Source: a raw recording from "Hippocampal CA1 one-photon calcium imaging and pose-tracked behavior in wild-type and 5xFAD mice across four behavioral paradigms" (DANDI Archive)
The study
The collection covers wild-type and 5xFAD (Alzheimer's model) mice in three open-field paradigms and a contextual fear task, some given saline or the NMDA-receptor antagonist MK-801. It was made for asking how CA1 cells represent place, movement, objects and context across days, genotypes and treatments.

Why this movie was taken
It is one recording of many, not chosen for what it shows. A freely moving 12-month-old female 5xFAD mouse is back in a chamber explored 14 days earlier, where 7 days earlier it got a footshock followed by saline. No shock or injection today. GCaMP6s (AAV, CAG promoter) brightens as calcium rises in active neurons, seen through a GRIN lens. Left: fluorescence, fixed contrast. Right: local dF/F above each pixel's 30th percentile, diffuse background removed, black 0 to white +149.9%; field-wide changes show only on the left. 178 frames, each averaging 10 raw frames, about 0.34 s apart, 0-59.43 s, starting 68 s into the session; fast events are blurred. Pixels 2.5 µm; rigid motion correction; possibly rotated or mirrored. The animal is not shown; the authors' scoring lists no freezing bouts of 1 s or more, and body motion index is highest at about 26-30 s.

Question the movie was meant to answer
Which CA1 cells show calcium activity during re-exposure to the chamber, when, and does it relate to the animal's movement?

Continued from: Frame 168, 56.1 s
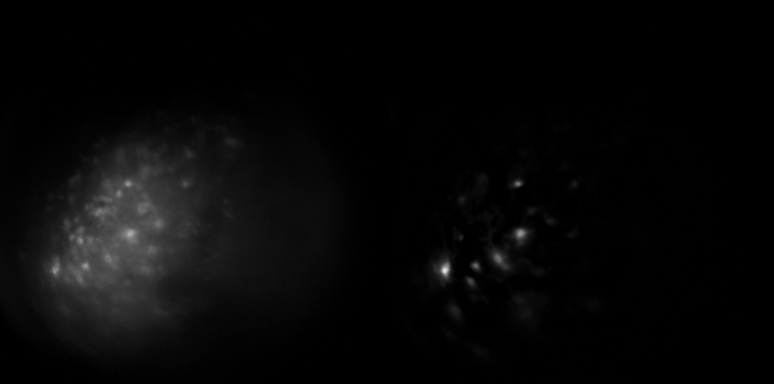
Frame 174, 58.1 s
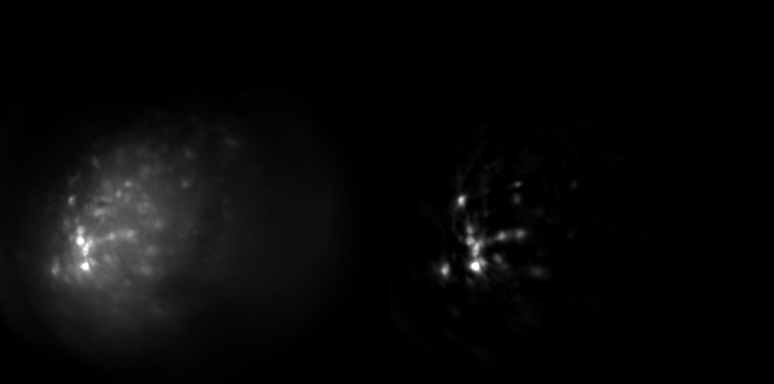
CA1 goes from one strong cell-specific burst to a rapid, connected-looking recruitment in the outer labelled region. The soma between the outer-margin cell and the inner pair climbs from moderate at 56.1 s to very bright by 56.7 s and stays there, suggesting repeated bursts, while that earlier trio slowly clears calcium.

A body beside the upper inner soma then emerges at 57.4 s, a tapering strand extends outward from it by 57.8 s, and a column of touching bodies above the bright soma lights by 58.1 s. A separate soma farther up rises on the same schedule, with fine strands above it. Because that cell joins across a gap, shared excitation fits better than contact spread alone. The branched pattern could be dendrites or an interneuron's processes; glial calcium waves are usually slower, but a glial contribution is not excluded.

The older cells keep dimming, arguing against field-wide brightening. This probable fourth group event builds while the animal is nearly still: the body motion index at 56-58 s is among the lowest of the recording so far, so strong movement is not required.

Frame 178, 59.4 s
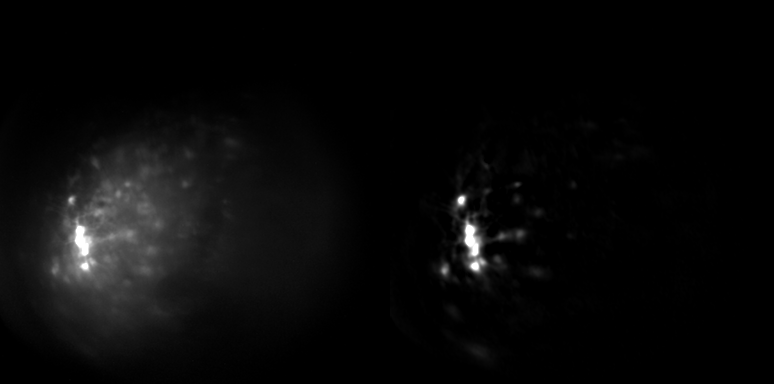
CA1 ends the recording with its strongest local recruitment so far, as touching somata in the outer column keep adding calcium faster than they clear it. The column's upper pair and the body below them climb steeply from 58.1 s and saturate the dF/F scale by 58.8 s, then the upper pair becomes very bright in raw fluorescence too, probably through repeated bursts. The separate soma farther up saturates alongside them, which again favours shared excitation over contact spread. Fine strands radiating around the column sharpen by 58.8 s, probably dendrites carrying calcium from back-propagating spikes or synaptic input.

The strand running inward dims while the column climbs, so it is probably not a dendrite of those somata as its connected look suggested, but separate bodies or processes with their own burst. The outer-margin cell also dims. Amyloid-related hyperactivity is possible but untested. Across the minute, recruitment occurred both during and far from peak movement, so movement alone does not explain it; place and context remain untested.

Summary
CA1 cells probably fire when their own combination of inputs crosses threshold. Each burst lets in calcium, and GCaMP6s then holds the light for seconds (decay constant about 5 s here), so brightness outlasts spiking. Across the minute a changing minority of cells was active. From 0 to 10 s somata switched on mostly one by one, including a touching triplet and a soma above it that rose at 6-8 s and was still fading at 20 s. Near-synchronous recruitment of the upper group followed at 10.4-12 s and 16.8-18.8 s, and a broader, weaker event at 30.9-32.9 s, suggesting shared excitation with separately timed bursts. Between these, a tight knot rose at 22.8-24.5 s, and an arc of cells filled in at 26.9-29.2 s, during the strongest movement, as the knot's base soma fired again. Activity then ran down to about 45 s, with a few small bursts. A single soma fired strongly at 47-48 s, lower cells followed at 51-56 s, and an outer column with a separate soma above it lit intensely at 57.8-59.4 s.

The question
The movie shows clearly which labelled cells became active and when: for example, the inner and upper cells at 11.4 s, the knot at 24.5 s, the outer and upper cells at 34.9 s, and the column at 59.4 s. It does not support a simple link to movement. Summed over cells, new calcium rises per 2 s window do not increase with the body motion index (rank correlation -0.32, not significant); the same test on a wild-type recording from this dataset gives +0.55. The arc and part of the knot joined the strongest movement (27-29 s), but another surge at 52-54 s recruited almost nothing, and the events at 11, 17-19 and 58-59 s came with below-median movement. Individual cells could still be tuned to movement, and one minute without position cannot separate movement from place. With no scored freezing or comparison context, memory of the shock is untested.

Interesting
1. The upper group was recruited together at about 11 and 17 s, sharing five of the eight cells active in the first event; the third event, at 32 s, used largely different cells. Onsets cluster more than when cells are shifted independently in time, but only the 17 s event clearly exceeds chance alone, and light mixing between neighbours may inflate this. Recurring assemblies or CA3 population bursts are possible. In mice exploring a new maze, synchronous CA1 ensembles occur in both immobility and running, more often in immobility (PMC12517686). Cell-by-cell extraction with simultaneous field recording and position would test it.

2. The outer column's territory was active repeatedly: the triplet and the soma above it early, the arc from 27 s, the column at the end. The soma above the triplet recurs in place at 6 and 58 s. Its long first signal is not evidence of hyperactivity: the display was saturated, and its unsaturated rim faded from about 8 s, though more slowly than in most cells. In APP/PS1 mice, hippocampal hyperactivity appears in running and is replaced by reduced activity in quiet wakefulness (PMC9723144). Two-photon work finds no shared place tuning among CA1 neighbours (PMC12933062), so touching cells firing together may partly be optical mixing. Comparing event rates with wild-type littermates and registering cells to plaque staining would help.

3. Fine strands radiated around the column at 58.8-59.4 s, and from an outer-margin cell at 24.5 s. They could be dendritic calcium, interneuron processes or glia, since CAG is not neuron-specific. The strands are convincing; their identity is uncertain. Two-photon imaging with cell-type-restricted GCaMP, or staining of the recorded tissue, would tell.

